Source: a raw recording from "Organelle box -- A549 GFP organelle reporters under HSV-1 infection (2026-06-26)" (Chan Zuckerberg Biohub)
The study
Live A549 human lung adenocarcinoma cells, each well carrying one GFP-tagged organelle marker, are left uninfected or given mCherry-tagged herpes simplex virus 1 (HSV-1) at MOI 3 and imaged on a spinning-disk confocal.

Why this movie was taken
It is one field of infected well B3, among 32 infected fields (wells B3, C3) and 9 uninfected fields (well A3) with this marker. The collection allows organelles to be compared with and without virus; this field was not chosen for what it shows. Four panels show the same field: top left, GFP-tagged SLC3A2 (plasma membrane marker), a maximum projection that may not span the cells' whole depth; top right, label-free phase, one plane; bottom left, the virus's mCherry, which fills infected cells, one plane; bottom right, Hoechst (DNA), one plane. There are 7 frames, at 0, 3, 6, 9, 12, 15 and 18 h after virus was added; 0.352 µm per pixel. Cells can move, divide or detach unseen between frames. Fluorescence is shown with gamma 0.7 and fixed contrast, and the brightest parts can saturate. Bleaching, drift and focus are not corrected. Fields of one well may overlap and are not independent replicates.

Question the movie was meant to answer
What, if anything, changes in the plasma membrane marker, cell shape, viral mCherry signal and nuclear DNA stain over 18 h after virus is added?

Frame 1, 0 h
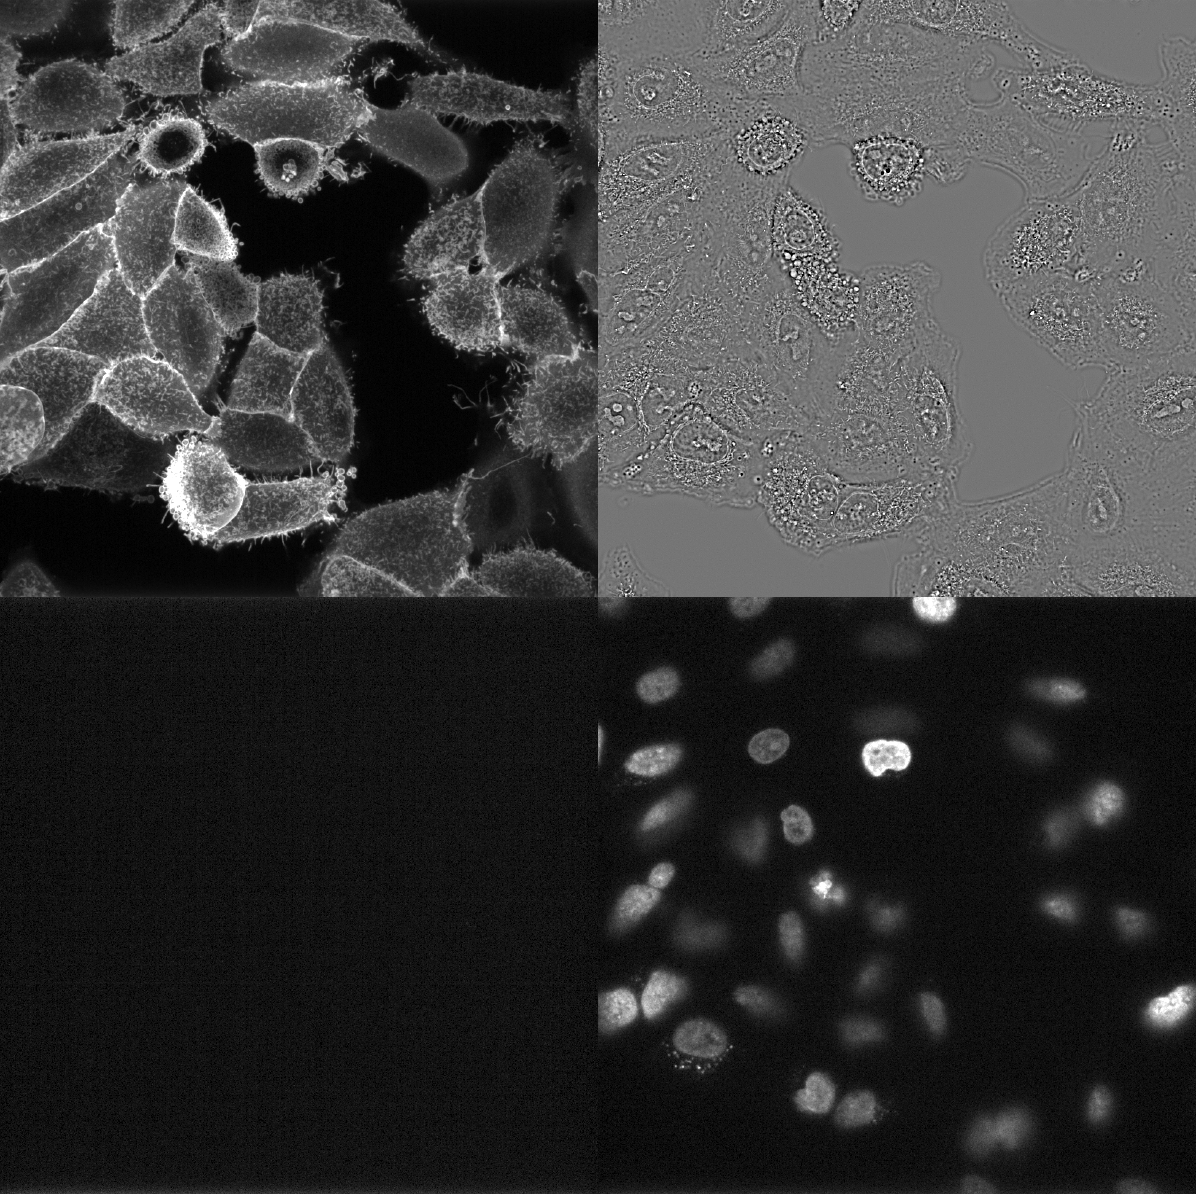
These A549 cells are lung carcinoma cells that grow as adherent, epithelial-like islands. GFP-SLC3A2 (CD98 heavy chain) reports their plasma membrane; the protein is known to partner amino-acid transporters such as LAT1 and to associate with β-integrins. Here it outlines shared cell borders, where two membranes lie together, and marks surface speckles and fine projections at free edges, probably microvilli, filopodia and retraction fibres. Expression or membrane folding varies, since one thick, domed cell is far brighter than its neighbours.

The experiment asks how HSV-1 remodels this surface. From other work, the virus fuses with host membranes, sends its genome into the nucleus, replicates there, and later puts viral glycoproteins into cell membranes while cells often round up. At MOI 3, about 95% of cells should receive at least one infectious unit if the titre holds on A549.

At 0 h no cell shows mCherry above background, as expected before viral gene expression. Most cells are spread and flat with oval nuclei; the blurred ones probably lie outside the single Hoechst plane. A few are already abnormal: two are rounded, one with a bright, lobed nucleus, and a granular cell has clumped, fragmented DNA, suggesting apoptosis. These form the pre-infection baseline and cannot be credited to the virus.

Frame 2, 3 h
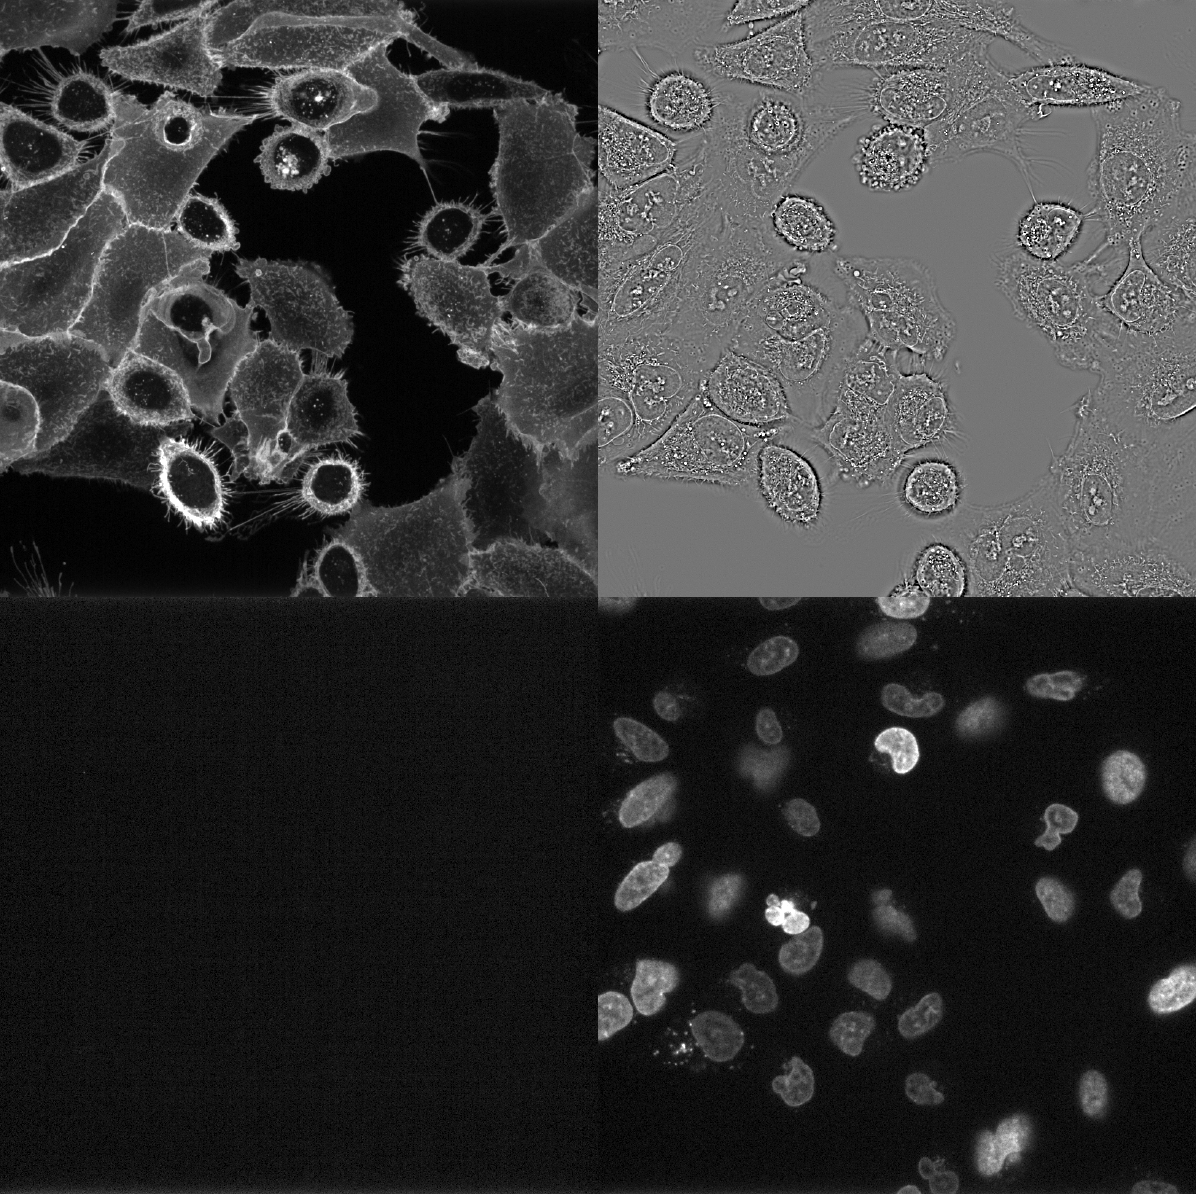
Many cells are pulling in and letting go of their neighbours before any viral mCherry is detectable. About eight to ten have become compact and thick, some tethered by long retraction fibres, while borders on the left of the island persist and other cells stay flat. Their nuclei remain uncondensed, so this is not mitotic rounding. Handling or medium change alone is an unlikely cause: three uninfected fields spread over the same 3 h, from about 60–64% to 71–76% cover, while this field slips from 76% to 73%. Early infection acting on actin and adhesions probably drives it, although the uninfected well is a separate one. Missing mCherry does not exclude infection, since the reporter needs time to accumulate.

SLC3A2 now rings dark interiors containing small puncta, probably endosomes. The rings do not show marker loss: the projection probably misses the tops of these thick cells, and focus has apparently shifted, as nuclei are sharper. That sharpness also makes the indented and lobed nuclei hard to call new.

The fragmented DNA, now in bright globules, lies beside an intact nucleus within cup-like membrane folds, perhaps a neighbour engulfing the apoptotic cell.

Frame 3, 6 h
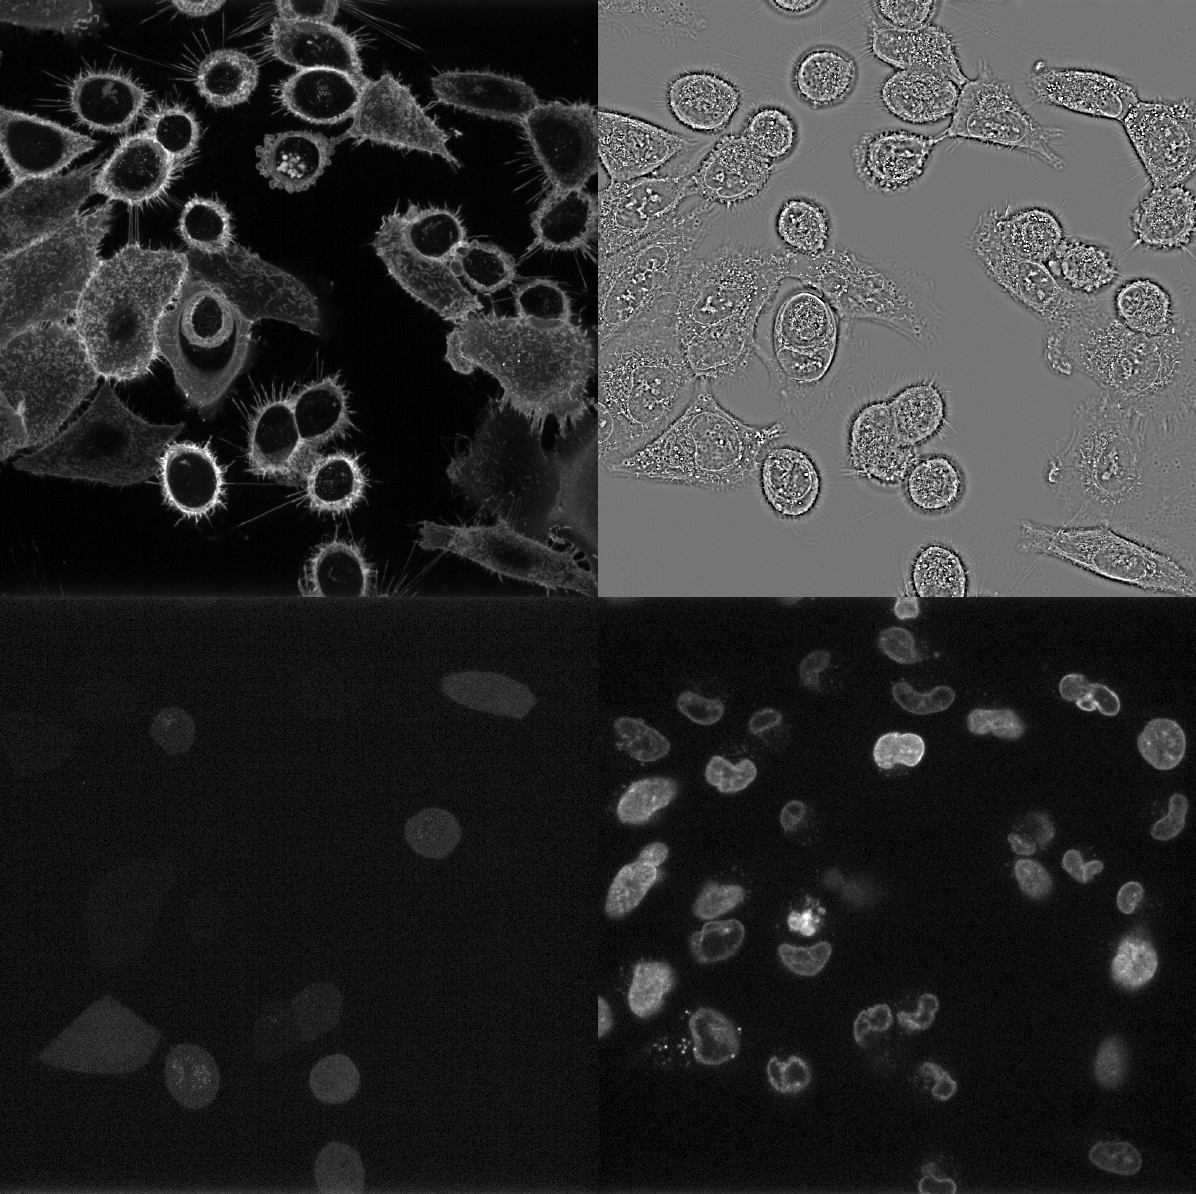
The virus is now expressing its reporter: about nine cells carry faint, cell-filling mCherry, with a few more at the detection limit, so infection has reached gene expression. Three cells that were compact by 3 h, along the lower edge of the island, are now positive, but other rounded cells remain dark while a flat, triangular cell is positive. Reporter level and rounding therefore do not track each other cell by cell.

The island has broken up further: most cells on its open sides are now round or spindle-shaped, the bright left-hand borders have largely gone, and cover falls from 73% to 53%. Uninfected fields reach 81–86% at this age, so the retraction goes with infection rather than with handling. SLC3A2 stays at the surface, in short ridges and spikes, probably membrane folded up as spread area shrinks.

Several nuclei are now indented or dark-centred with DNA at the rim; about a quarter have a centre dimmer than the rim, against almost none in uninfected fields. This fits replication compartments pushing chromatin outward, as known for HSV-1 [PMC6832731], although rounding can also deform nuclei.

The fragmented DNA now lies inside a membrane ring, beside a crescent nucleus, and phase shows a granular body enclosed within the host, which strengthens the engulfment reading.

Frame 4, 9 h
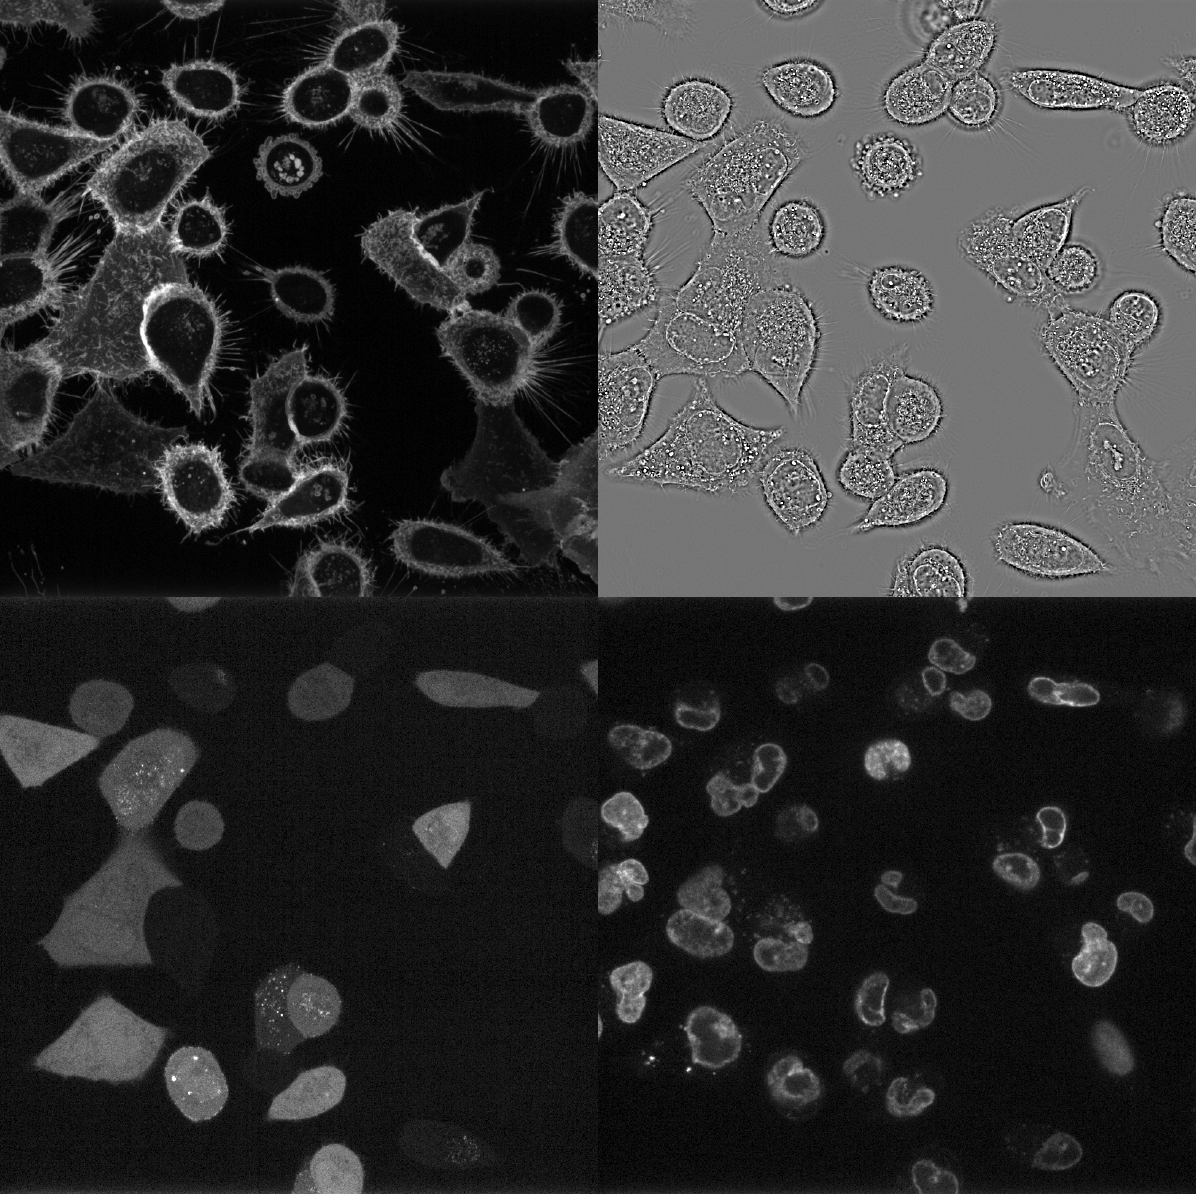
Viral gene expression is spreading and strengthening fast: about sixteen cells now carry clear mCherry and another eight or nine are fainter, and most cells positive at 6 h are brighter. At this stage, reporter accumulation and staggered entry or first-round kinetics could explain the new positives; whether progeny virus contributes cannot be told. Several cells also hold bright mCherry puncta, possibly reporter or autofluorescent material in lysosomes.

Shape remains loosely coupled to reporter level. The lower-left triangular cell is strongly positive yet spread, whereas a right-hand flat cell has contracted into a spiky polygon without detectable mCherry. Two round positive cells appear to have become pointed, so rounding is not strictly one-way. SLC3A2 still marks surfaces and long retraction fibres, but its mean signal over cells is about a third below the start. One uninfected field has also dimmed, by a quarter, and cell shape has changed, so loss cannot yet be claimed.

More nuclei show rim-weighted or crescent DNA, consistent with replication compartments, but one compact mCherry-dark cell has this too.

The inner membrane ring is no longer visible, and its bright DNA has given way to dimmer grains beside the host nucleus. The engulfed corpse may be breaking up, or may have moved out of the imaged plane.

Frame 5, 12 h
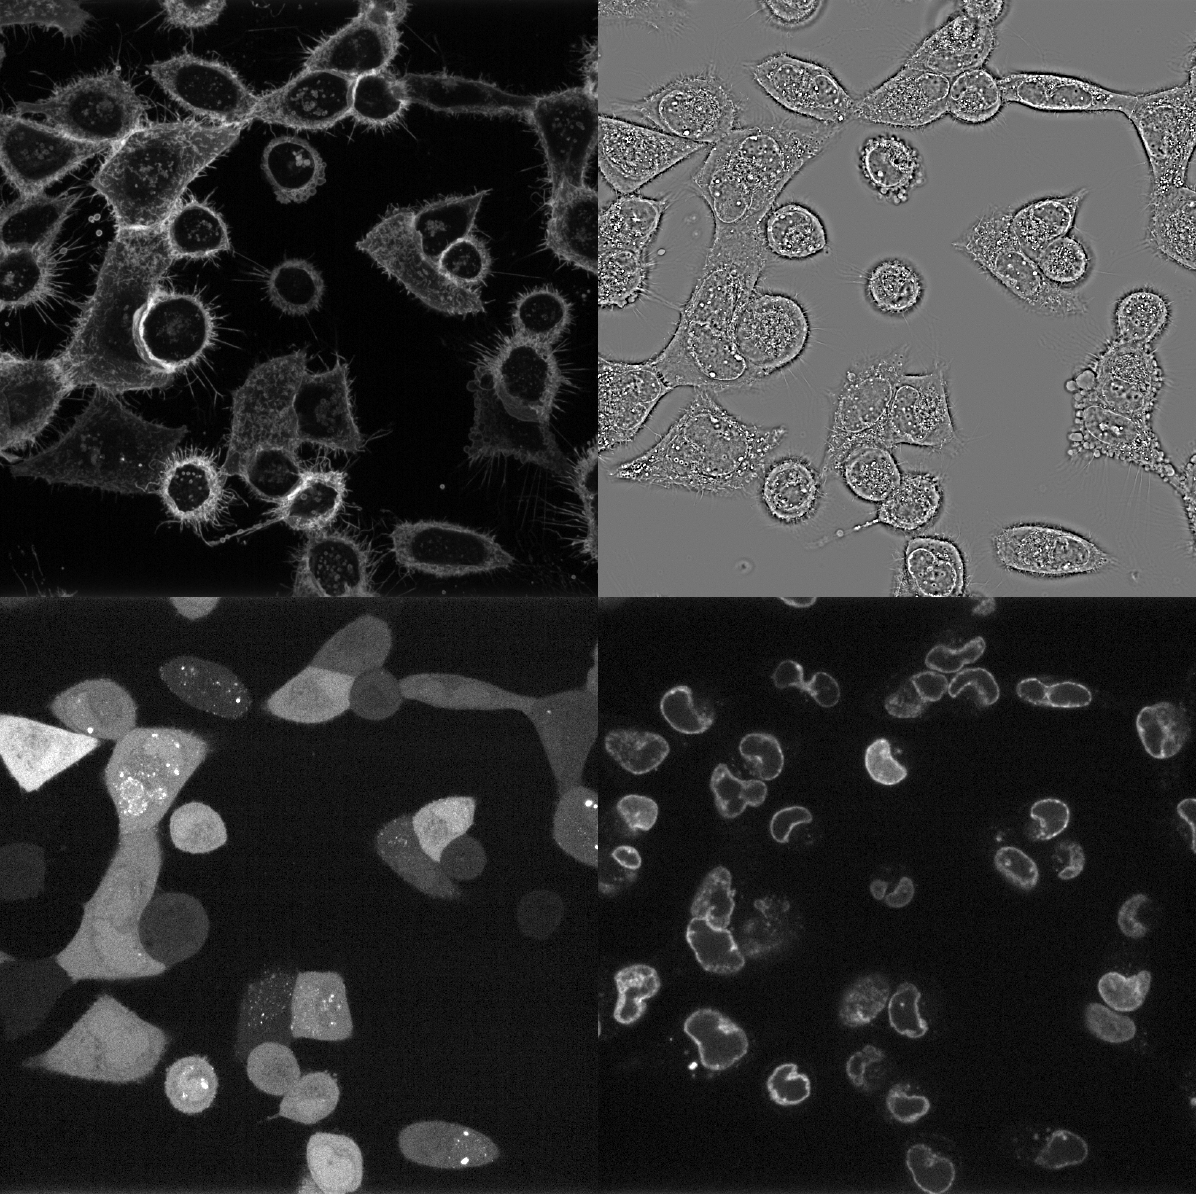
Viral gene expression is now mainly strengthening: about thirty cells carry mCherry, only about five of them newly detectable, while those already faintly positive at 9 h have brightened strongly. Three of the newcomers touch brighter cells, which would fit cell-to-cell spread, but two do not, and late-starting first-round infections would look the same. In one upper-left cell the mCherry puncta have enlarged, and a ring of them overlies its lower, lobed nucleus; whether they sit inside the nucleus or above it cannot be told.

DNA is more often confined to a thin rim or crescent, including in the spread triangular cell, whose nucleus was more textured at 9 h. This strengthens the case for growing replication compartments, since that cell never rounded.

Several positive cells have respread and regained contacts, forming a chain across the top, so early contraction was not terminal. Others move the opposite way: a teardrop cell has rounded, and a flat, mCherry-dark cell on the right has contracted and blebs. SLC3A2 persists at surfaces but is dimmer, about 40% below the start per area of cell, while internal puncta are clearer in several cells, perhaps from endocytosis or altered focus.

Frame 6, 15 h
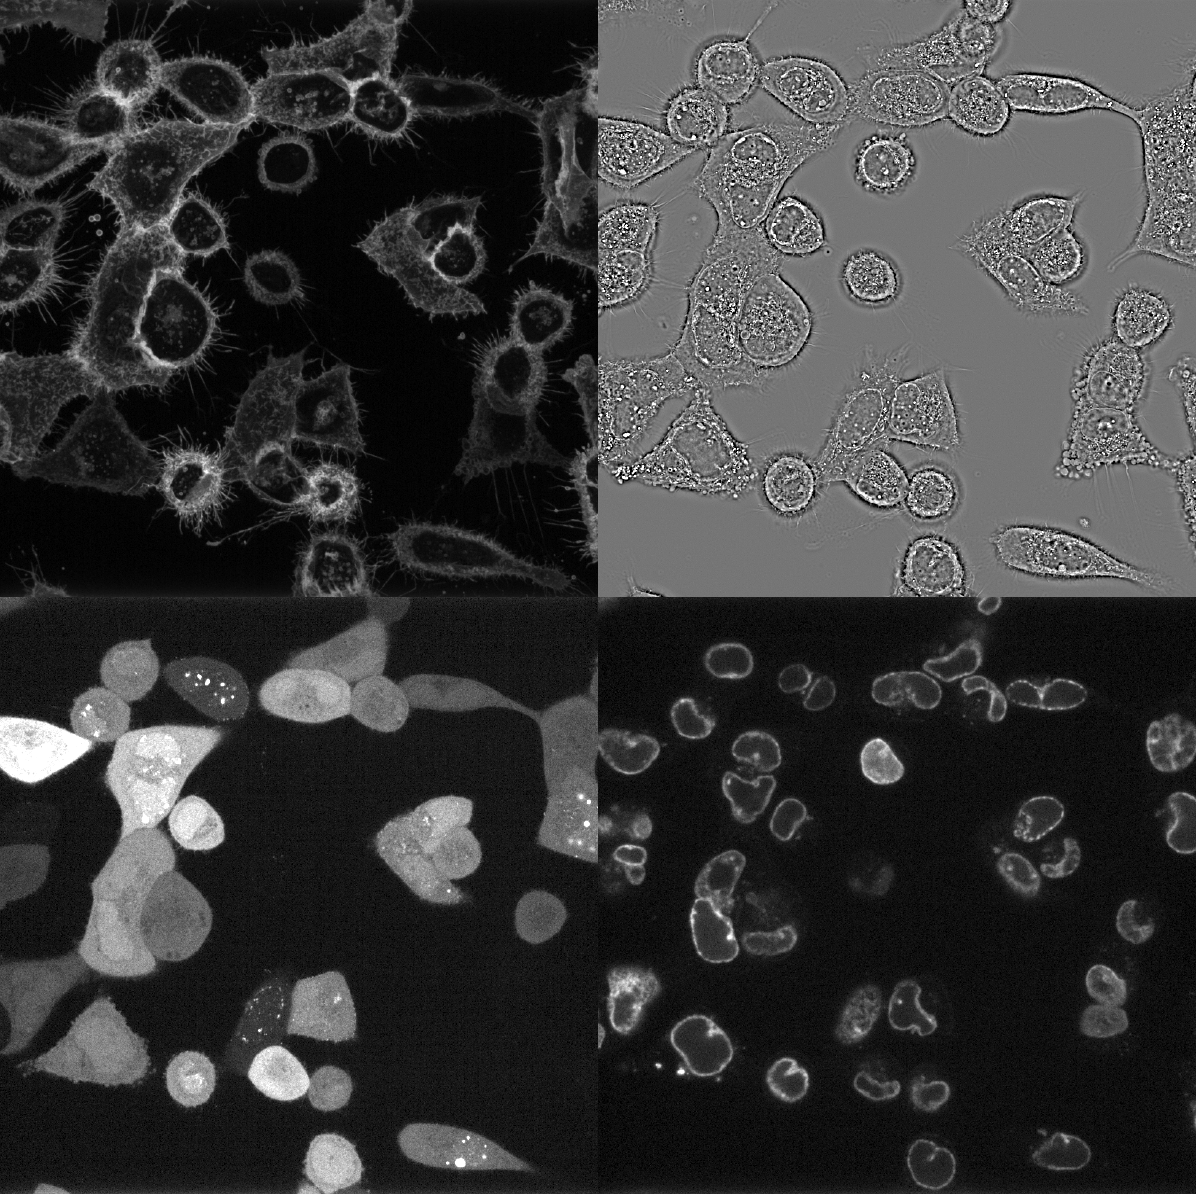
Infected cells are now mainly building up viral product rather than newly switching on: few positives are added, but most existing ones brighten, including a round cell beneath the lower cluster, and mCherry across the field rises by nearly half. In several cells mCherry is now enriched over Hoechst-defined nuclei, most clearly both nuclei of the upper-left cell. Freely diffusing reporter filling DNA-poor replication compartments could explain this.

Neighbours in the right-hand trio now have more similar mCherry levels. Fusion is possible, but SLC3A2 still marks a bright internal border, so independent accumulation fits too.

The triangular cell, long spread, now contracts and blebs around a thin-rimmed nucleus. A contracted left-edge cell respreads, while a mCherry-dark round cell has fewer blebs, so blebbing is not necessarily terminal. Two round cells replace one at upper left. The newcomer probably crawled in: an mCherry-positive cell has left the top edge, and the newcomer trails a long fibre back that way.

SLC3A2 stays at surfaces but keeps fading, to a little over half its starting level per area of cell. Spread area has hardly changed since 9 h, and uninfected fields do not fade this much, so rounding or bleaching alone is a poor explanation.

